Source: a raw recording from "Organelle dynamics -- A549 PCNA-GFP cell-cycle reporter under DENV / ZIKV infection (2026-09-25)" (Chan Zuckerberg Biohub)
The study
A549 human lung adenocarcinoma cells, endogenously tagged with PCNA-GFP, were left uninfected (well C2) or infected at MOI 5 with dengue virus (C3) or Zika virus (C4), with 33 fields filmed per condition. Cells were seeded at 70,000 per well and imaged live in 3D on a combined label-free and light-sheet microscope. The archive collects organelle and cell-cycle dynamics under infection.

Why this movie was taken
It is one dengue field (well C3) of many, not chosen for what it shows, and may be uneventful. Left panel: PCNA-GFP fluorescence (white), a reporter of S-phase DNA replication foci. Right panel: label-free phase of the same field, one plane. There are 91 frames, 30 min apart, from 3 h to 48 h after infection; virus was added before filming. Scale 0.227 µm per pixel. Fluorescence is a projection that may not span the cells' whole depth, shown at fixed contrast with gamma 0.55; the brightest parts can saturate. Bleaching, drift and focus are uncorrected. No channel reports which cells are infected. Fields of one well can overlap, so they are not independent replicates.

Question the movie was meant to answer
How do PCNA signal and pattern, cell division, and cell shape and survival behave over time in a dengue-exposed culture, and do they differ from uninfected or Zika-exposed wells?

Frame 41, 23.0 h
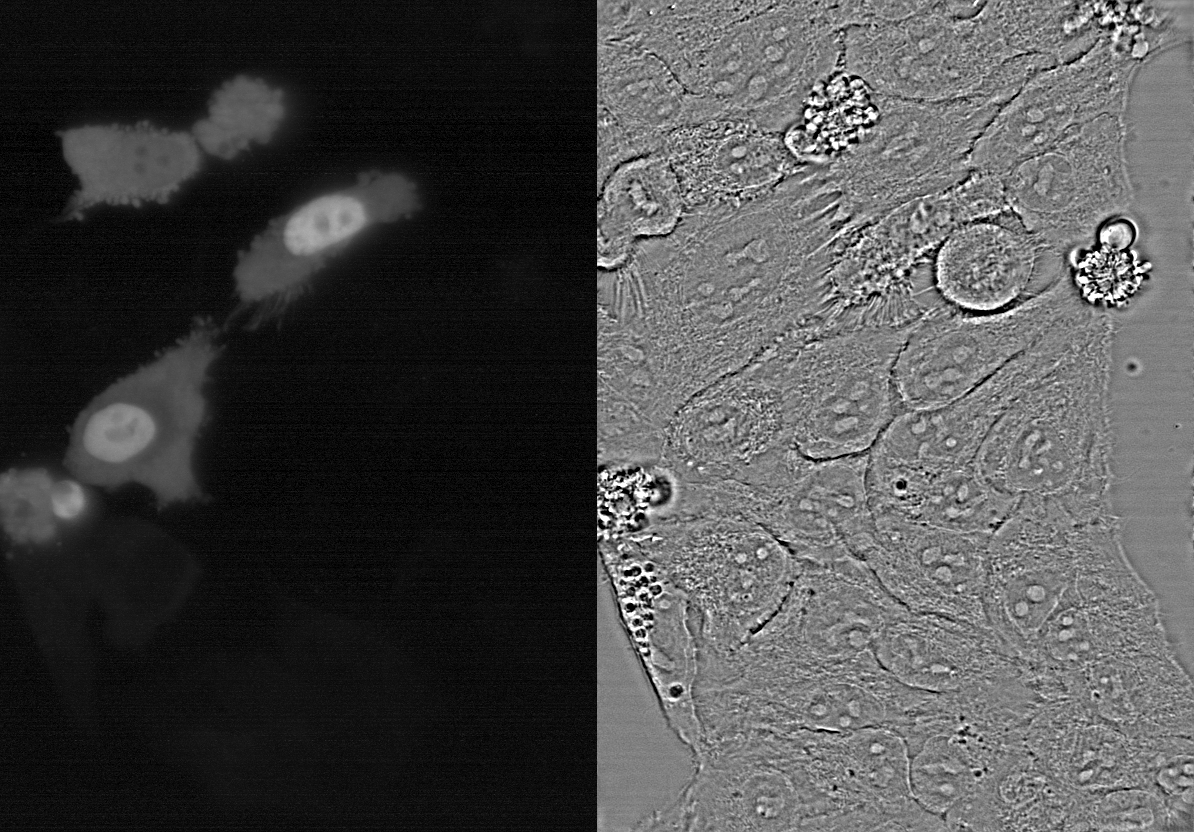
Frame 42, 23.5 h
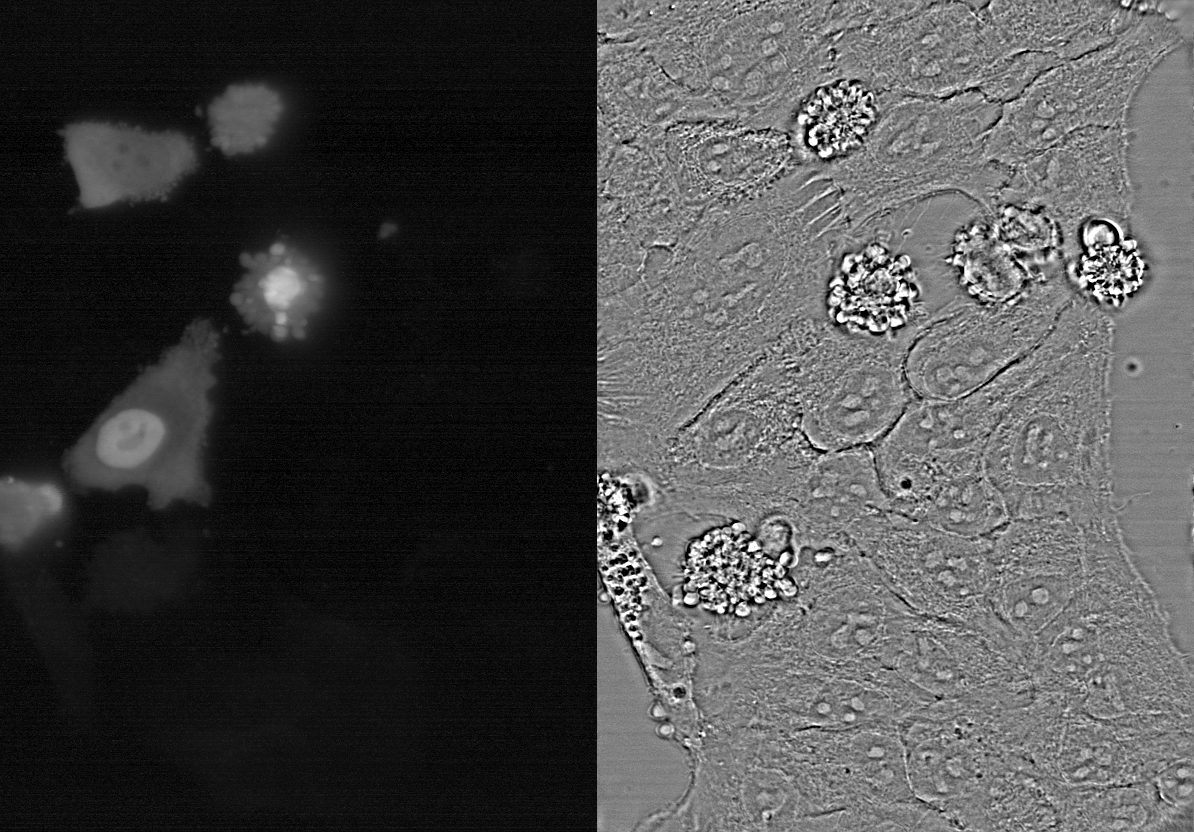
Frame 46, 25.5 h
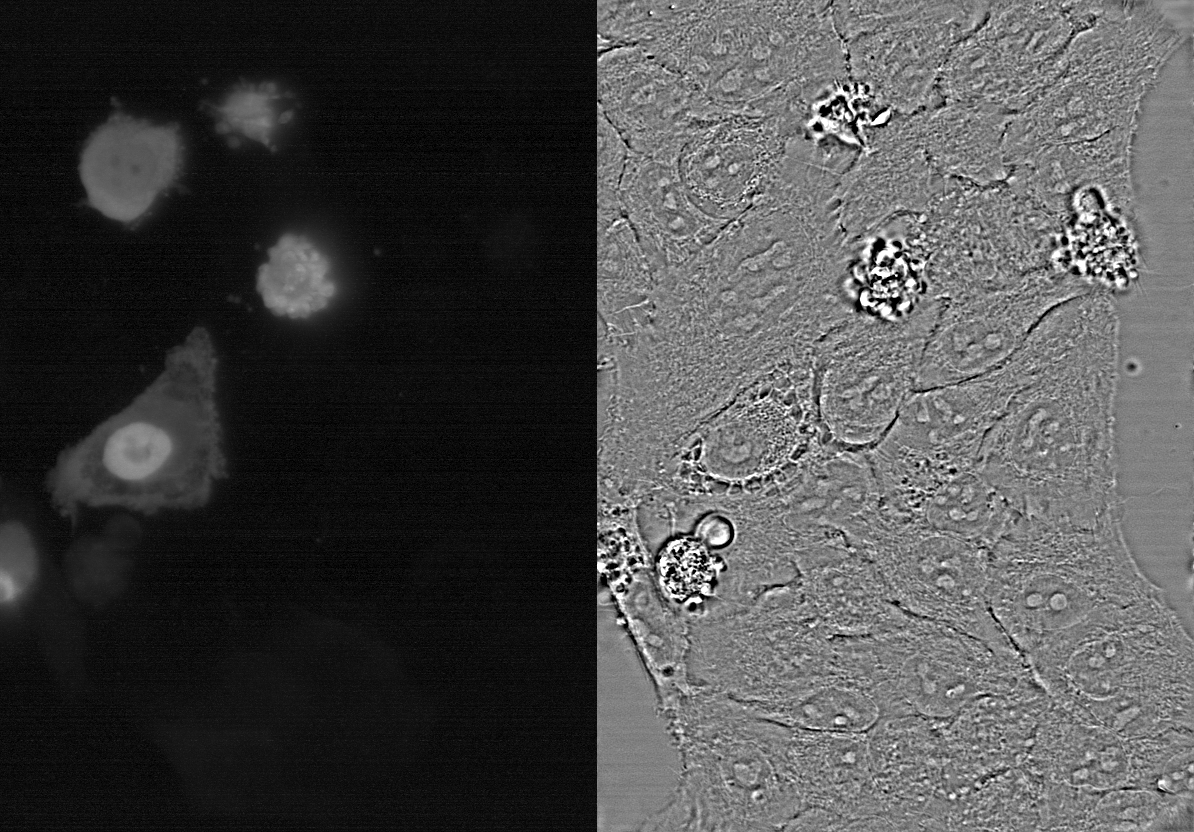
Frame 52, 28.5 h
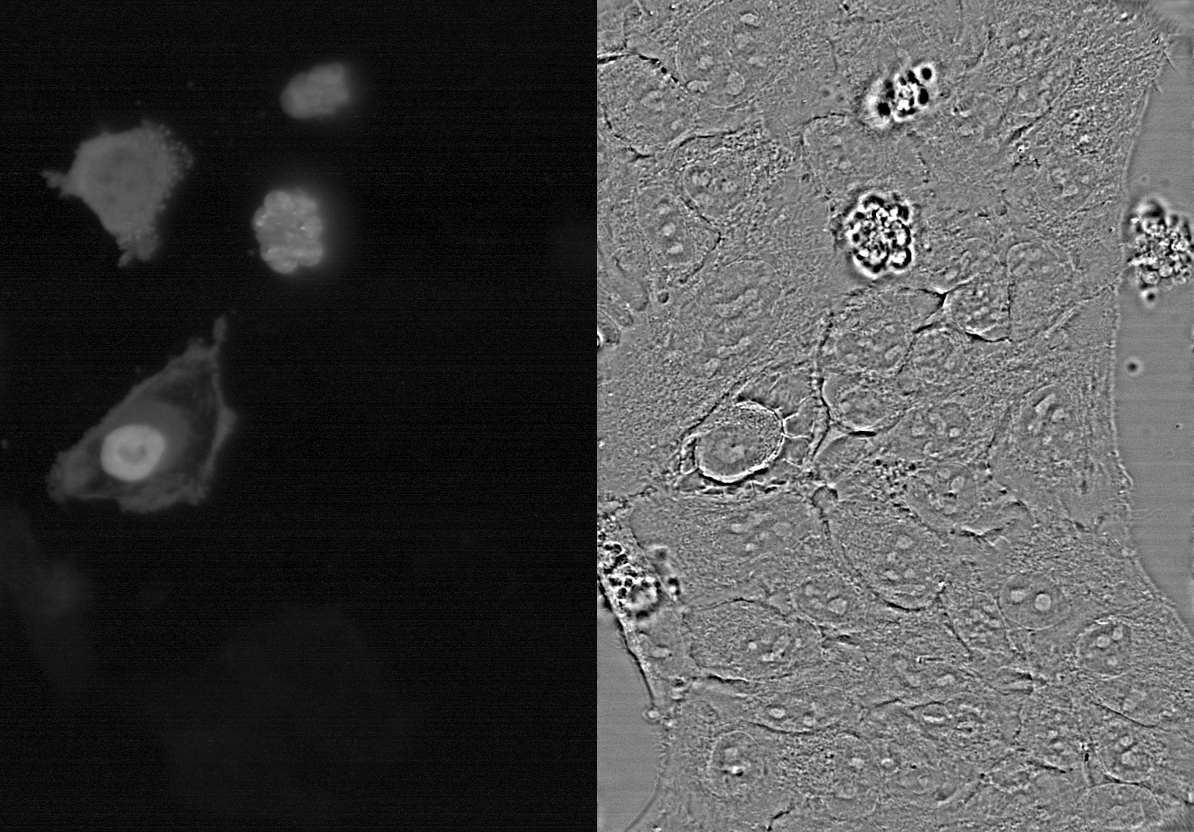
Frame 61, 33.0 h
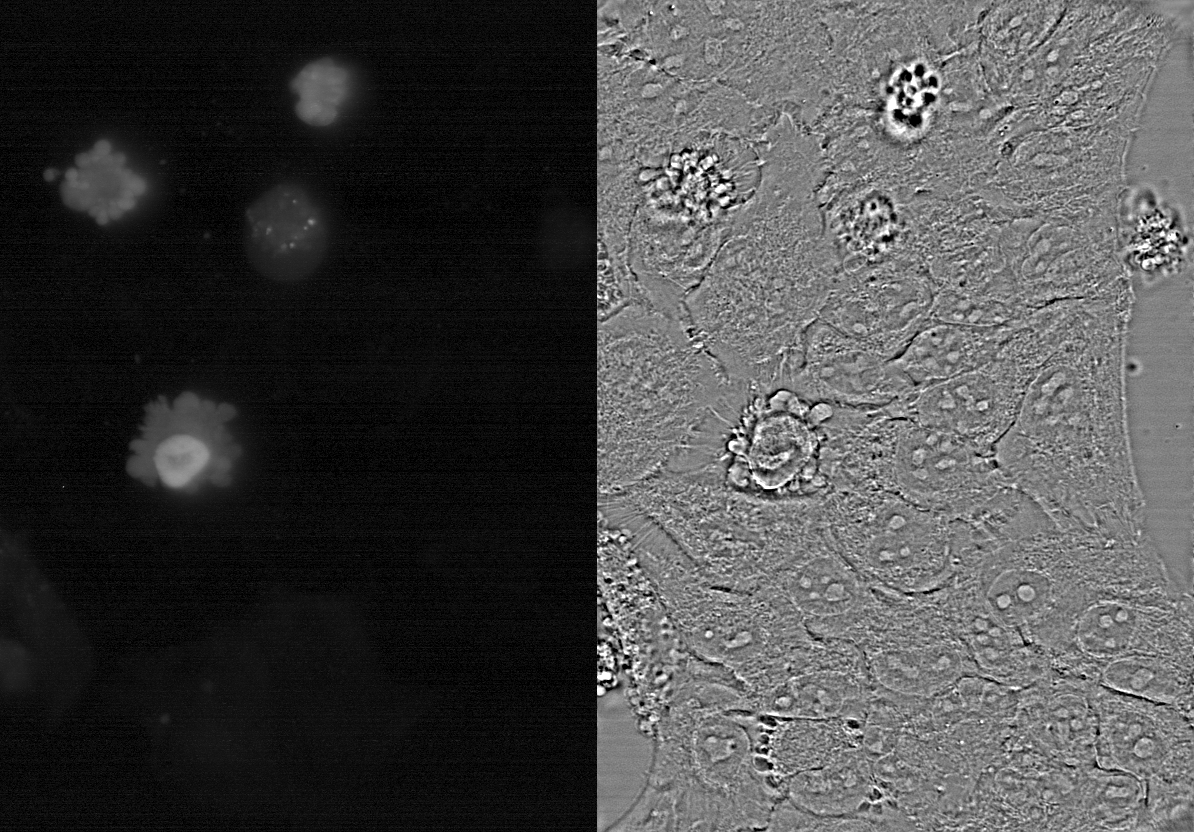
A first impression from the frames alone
Vacuolation splits the cytoplasm into a perinuclear island and a cortical rim, then partly reverses before death. Seen: small compartments ring the nucleus at 25.5-26 h and become fewer and larger. By 28.5-31 h a PCNA-free crescent separates PCNA-containing cytoplasm around the nucleus from a bright rim under the cell edge. The spaces narrow by 31.5 h, yet the cell collapses by 33 h. Nuclear PCNA stays smooth and enriched throughout. Partial recovery is unexpected if vacuolation simply leads to rupture. Inference: swollen ER, endosomes or macropinosomes that fuse and later lose fluid; a dengue or ER-stress link is only a guess. It is a single cell.

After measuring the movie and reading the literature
Giant vacuoles swell, merge and drain before death
In a dengue-exposed culture, a lung cancer cell filled with clear bubbles that merged into one large space and then almost disappeared within about eight hours, yet the cell died half an hour later, while one other dengue-exposed cell lost its bubbles and stayed intact for at least four hours.

First, what could not be tested: no z-stack, infection marker or organelle marker is available, and automated counting by condition failed, firing in uninfected fields too. Cause, organelle and infection status are therefore inferred.

The named cell is a surviving daughter of a division at about 14.5 h. Its nuclear PCNA is smooth, so it is not in visible S phase. At 24.5 h its cytoplasm turns granular, and by 25 h clear compartments ring a core of nucleus and dense organelles. They swell into a honeycomb, the septa disappear, and one crescent separates the core from a PCNA-containing rim. PCNA-poor projected area rises from 5% of the cytoplasm at 25 h to 45.5% at 29.5 h, as separate voids fall unevenly from ten to two. By 32.5 h it is 5.8%. Half an hour later the cell blebs and rounds up, and its nucleus then breaks apart. The observation stands, with a more complete reversal than described.

Projection could have distorted the amounts. Voids keep a third of the cytosol signal, total fluorescence dips by about a quarter and partly returns, and the outline shrinks by a tenth as the voids close. It could hardly have produced the event, because the one-plane phase image shows the same compartments.

Five clear vacuolated cells were found: three in this movie, one in dengue field 0316, one in the Zika field. The spaces vanished in 4 of 4 dengue-exposed cells and in 0 of 1 Zika-exposed cell, which collapsed. Afterwards one died, one probably died (matched by place, not tracked), one stayed intact for at least four hours and one was not followed. A further edge cell still had large compartments at the end of the main movie, which speaks against a general rule. The other dengue field had no clear case. Two uninfected fields, seen every 1.5 h, had only dark droplets, but events of about an hour could be missed, and each condition is one well.

The best account is swelling and merging of an intracellular compartment that later collapses. ER swelling would fit published Zika vacuolization; endolysosomal swelling would fit vacuoles that collapse after drug washout. Fluid loss, rupture inward and emptying outside cannot be told apart. A fold or overlying neighbour is unlikely but not excluded.

The nearest paper opened, PMC7508361, shows Zika vacuolization and paraptosis in fixed myoblasts. What may be new is the filmed spontaneous vanishing in dengue-exposed A549 cells with mixed fates. The key Zika paper could not be opened, so that gap is weak. Organelle and NS3 markers, z-stacks, and counts across the 33 fields per condition would settle it.

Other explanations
1. Endolysosomal or macropinosome swelling: for, phase-lucent vacuoles that merge, and drug-induced endolysosomal vacuoles collapse after washout (PMC10803372); against, no inducer was added. No organelle marker, untested. About 35%.
2. Overlying neighbour, extracellular fold or retraction: for, voids keep 0.33 of cytosol signal and there is no z-stack; against, many septated compartments come first, the outline is steady during growth, and both channels agree. About 7%.
3. Spaces rupture into the cytosol or empty outside rather than lose fluid: outline shrinks about 10% as they close. Cannot be separated at 30 min in one plane. About 30% as the route of closing.
4. Stress unrelated to virus (culture, light): for, one well each, no infection marker, controls seen only every 1.5 h; against, 0 of 2 controls under the same imaging. About 35%.
5. Focus, display or bleaching artefact: neighbours and nuclear signal are steady. Under 2%.

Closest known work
Nearest opened: PMC7508361 (passages): Zika in human myoblasts, strong vacuolization, caspase-independent, called paraptosis. Same: flavivirus vacuolation with death. Differs: Zika, fixed EM, no reversal in the passages read.
PMC9555206 (opened by passages): 88% of Zika-infected neural progenitors vacuole-positive, lowered by heparin. Differs: fixed EM, other virus and cell.
PMC10803372 (opened by passages): endolysosomal vacuoles collapse after drug washout. Same: reversal. Differs: drug, not virus.
PMC5470047 (Monel 2017): tried, not in the open collection, so not read; cited in checks for Zika vacuolization and paraptosis-like death. Whether it films reversal is unchecked.
PMC8121593 (abstract only): dengue exposure vacuolates monocytic phagocytes.
PMC9267113 (abstract only): jaspine B vacuolates A549, so A549 can do this without virus.
Left as possibly new: filmed spontaneous vanishing of merged vacuoles in dengue-exposed A549, 4 of 4 clear cells, fates mixed.

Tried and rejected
Two automated phase detectors were meant to count vacuolated cells by condition. The second picked up the known cells (up to 11 objects per cell), but both also fired in nearly every field, controls included (even at the strictest setting, clusters in 21 frames of each uninfected movie), so they give no usable rate and do not show absence in controls. Contact sheets of the Zika field and a close-up of the second 0316 cell could not be displayed; the Zika field was seen in nine full frames and one close-up. The cause of the total-fluorescence dip is unresolved.

